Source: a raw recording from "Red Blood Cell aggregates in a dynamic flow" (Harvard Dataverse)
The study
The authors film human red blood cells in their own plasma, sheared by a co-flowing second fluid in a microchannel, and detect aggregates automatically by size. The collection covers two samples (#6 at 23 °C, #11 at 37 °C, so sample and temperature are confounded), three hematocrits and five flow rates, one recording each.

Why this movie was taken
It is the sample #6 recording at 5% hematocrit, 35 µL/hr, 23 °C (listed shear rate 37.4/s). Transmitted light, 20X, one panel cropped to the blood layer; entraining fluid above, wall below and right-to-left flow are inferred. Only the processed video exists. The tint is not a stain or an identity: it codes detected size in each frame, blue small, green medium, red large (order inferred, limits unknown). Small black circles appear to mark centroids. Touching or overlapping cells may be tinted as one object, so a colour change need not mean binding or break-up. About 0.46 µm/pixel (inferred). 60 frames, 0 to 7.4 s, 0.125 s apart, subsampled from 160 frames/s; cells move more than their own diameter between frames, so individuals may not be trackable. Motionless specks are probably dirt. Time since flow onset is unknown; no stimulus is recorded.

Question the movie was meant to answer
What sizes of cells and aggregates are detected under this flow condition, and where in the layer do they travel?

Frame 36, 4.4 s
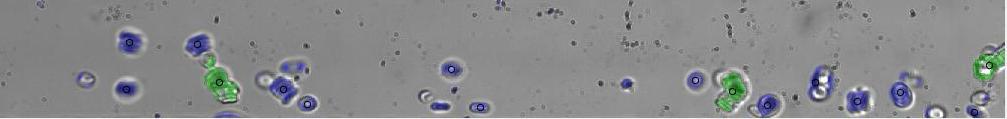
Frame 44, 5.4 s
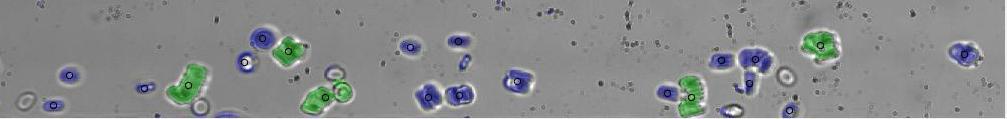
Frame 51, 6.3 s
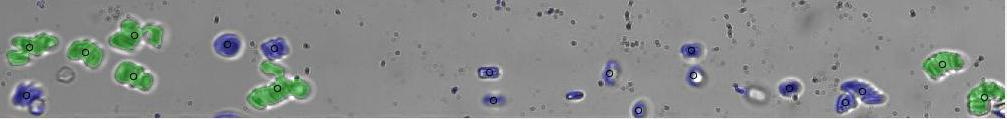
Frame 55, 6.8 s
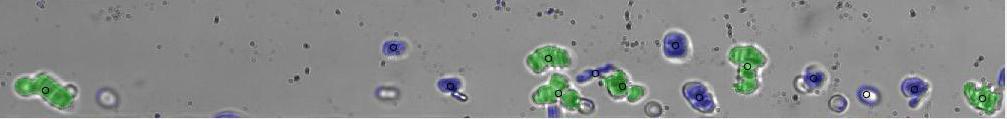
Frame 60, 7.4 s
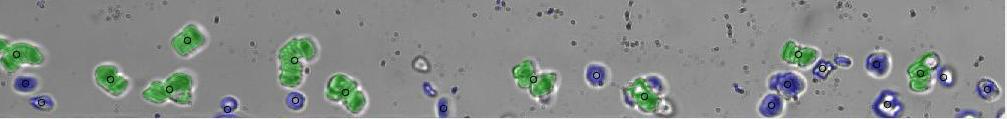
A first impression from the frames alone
A bent rouleau keeps its concave side toward the wall through a round phase, so its rotation axis can be read. The followed stack looks crescent-shaped at 6.3-6.5 s, small and round at 6.6 s, crescent-shaped again at 6.8-6.9 s, and curved at 7.1 s and probably at the exit. Its concave side appears to face the wall each time. Tumbling driven by the wall-normal gradient turns a stack within the image plane: it would reverse the concavity and would not by itself turn the stack end-on to the viewer. Rotation about the wall-normal axis, driven by shear along the viewing depth, would give a round phase and preserve the concavity. The slow wall-side cluster of 6.3-6.8 s instead swings within the image plane. Box-to-round cycling versus in-plane swinging might therefore show which shear component loads each rouleau, and roughly how far it is from mid-depth. The notes report the tumbling but not this difference in axis.

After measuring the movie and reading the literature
A bent cell stack turns toward the viewer
In one recording a curved stack of red blood cells closes to a disc and re-opens with its hollow side facing the same way, as expected if flow that varies along the viewing direction turns it end-on, but its style of turning did not reveal how deep it lay.

Two parts of the proposal lack support and come first. Turning style did not track speed (n 24 here, n 21 in the slow movie) nor sharpness in the slow movie, so it is not shown to report depth or shear component. Depth itself was never measured, so the cause of the turning is inferred.

The observation itself is real. A bent rouleau lies on one straight track in 10 of 10 frames, 51-60. Its width swings between 27 and 43 px while its height stays at 24-31 px; in frame 54 it is a disc without bands or notch. The hollow side has the larger deficit toward the wall in 9 of 9 measured frames, clearly in 5. Frame 52, which the first reader did not see, is tilted and less tidy.

Turning within the image plane cannot collapse an outline at constant height. A rigid rotating body fits better with shear along the viewing depth (R2 0.83) than with wall-normal shear (0.43), and this survives removing any single frame, 9 of 9. Synthetic controls separate the pure cases but not tilts near 45 degrees. The fitted rate, 3-3.9 per frame, exceeds the wall-normal gradient of 0.77. Depth shear in a 60 µm channel could supply it, but the stack's speed is ordinary for its height, so the expected slowing is not shown.

In 5H_Q7_5_6, sampled finely enough to avoid aliasing, one bent stack keeps its notch side through compact phases, facing away from the wall; its fit is moderate (0.64 depth, 0.11 in-plane). The facing direction is therefore kept but not imposed by the wall. That makes 2 of 2 clean bent stacks, in 2 of 4 movies. A wider automatic survey gave 14 same and 4 flipped events, but mostly from objects that are not bent stacks, so I claim nothing beyond the two.

Depth shear fits better in 21 of 24 selected tracks here, including the reader's wall-side cluster (0.74 vs 0.64), but only 13 of 24 beat shuffles at p 0.05 and 3 favour in-plane. This argues against a clean split into in-plane and depth rotators without proving one cause. Jeffery theory allows several orbits under one shear, set by starting orientation; that is a likely, untested reason for the null.

Projection and subsampling limit rate and axis, yet could not create the disc phase. I found no report of this in the record or the parts of the companion paper read; the linked paper was unavailable. The physics is known (PMC8000912); the bent rouleau as an orientation marker is a small new case.

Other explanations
1) In-plane tumbling caught at lucky phases: about 4%. For: aliasing; in-plane p 0.08. Against: disc phase at constant height; R2 0.43 vs 0.83; the slow movie shows the same cycle finely sampled. 
2) Frame 54 is another object: about 2%. Against: on track, nothing else there. Dropping frame 54 still gives 0.78 vs 0.32. 
3) The stack bends, compacts or rearranges instead of rotating: about 8%. For: frame 52 looks two-block; a rigid fit leaves 11% or more unexplained. Against: end-on texture in 54, return to the same arc and length, order-dependent fit. 
4) Mixed shear, kayaking: a probable refinement, not excluded. For: free fit 10-20 degrees off depth; chord tilt alternates. It would also explain why swinging and cycling do not separate by speed: one shear gives different orbits from different starting orientations. Untested here. 
5) The wall or lift holds the hollow side toward the wall: about 3%. Against: opposite facing in the slow movie. 
6) Tint or outline artefact: under 2%. Grey texture and bright halo show the same shapes.

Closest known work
Nearest opened: PMC8000912 (passages), a review of non-spherical particles: Jeffery orbits about the vorticity axis; tumbling, kayaking, log-rolling; orbit set by starting orientation; extended to general shear and most axisymmetric particles. Same: the physics. Left as new: a bent rouleau whose hollow side serves as orientation marker through an end-on phase, in 2 stacks. 
PMC8767062 (passages): single red cells viewed along the flow gradient, orbital angle read from images. Same: orientation from a view along the gradient. Differs: single cells in viscous dextran. 
PMC6053157 (opened in part): same lab and device type; no rotation analysis found. 
PMC8113559 (opened by word search): 2D aggregation simulation; no match for rotation, tumbling or orientation. 
PMC5554189 (not opened; abstract): rouleau shape and buckling at equilibrium.

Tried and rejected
Depth from speed: speeds at one height are broad and some links ambiguous. First fit capped at 20 /s failed (R2 0.42 or less); widened. Notch survey: mostly unsuitable objects. 
Population fits are suggestive only. Main movie: depth fits better in 21 of 24 selected tracks (13 of 13 with R2 over 0.6), but shuffle p is 0.05 or less for depth in only 13 of 24 and for in-plane in 4 of 24, only 25 shuffles each, and many fitted rates sit near the grid limit. Three tracks favour in-plane (#45, #53, #50), all poorly fitted; #46 and #14 are near ties. 5H_Q7_5_6: depth better in 30 of 34, 20 of 21 well-fitted, 18 of 21 by more than 0.05 and 1 of 21 for in-plane; stack #5 misses the well-fitted cut. Shuffles are not meaningful for smooth slow tracks. 
Listed interval: 0.125 s gives 0.4-0.5 mm/s, while nominal total flow through 110 x 60 µm implies about 7 mm/s (my arithmetic; unresolved), hence per-frame units. 
Excerpting and projection: authors' subsampling makes the cycle aliased; a 2D outline cannot give the sign of depth or separate bending from rotation by itself. They could mimic a rate, but not the disc phase.

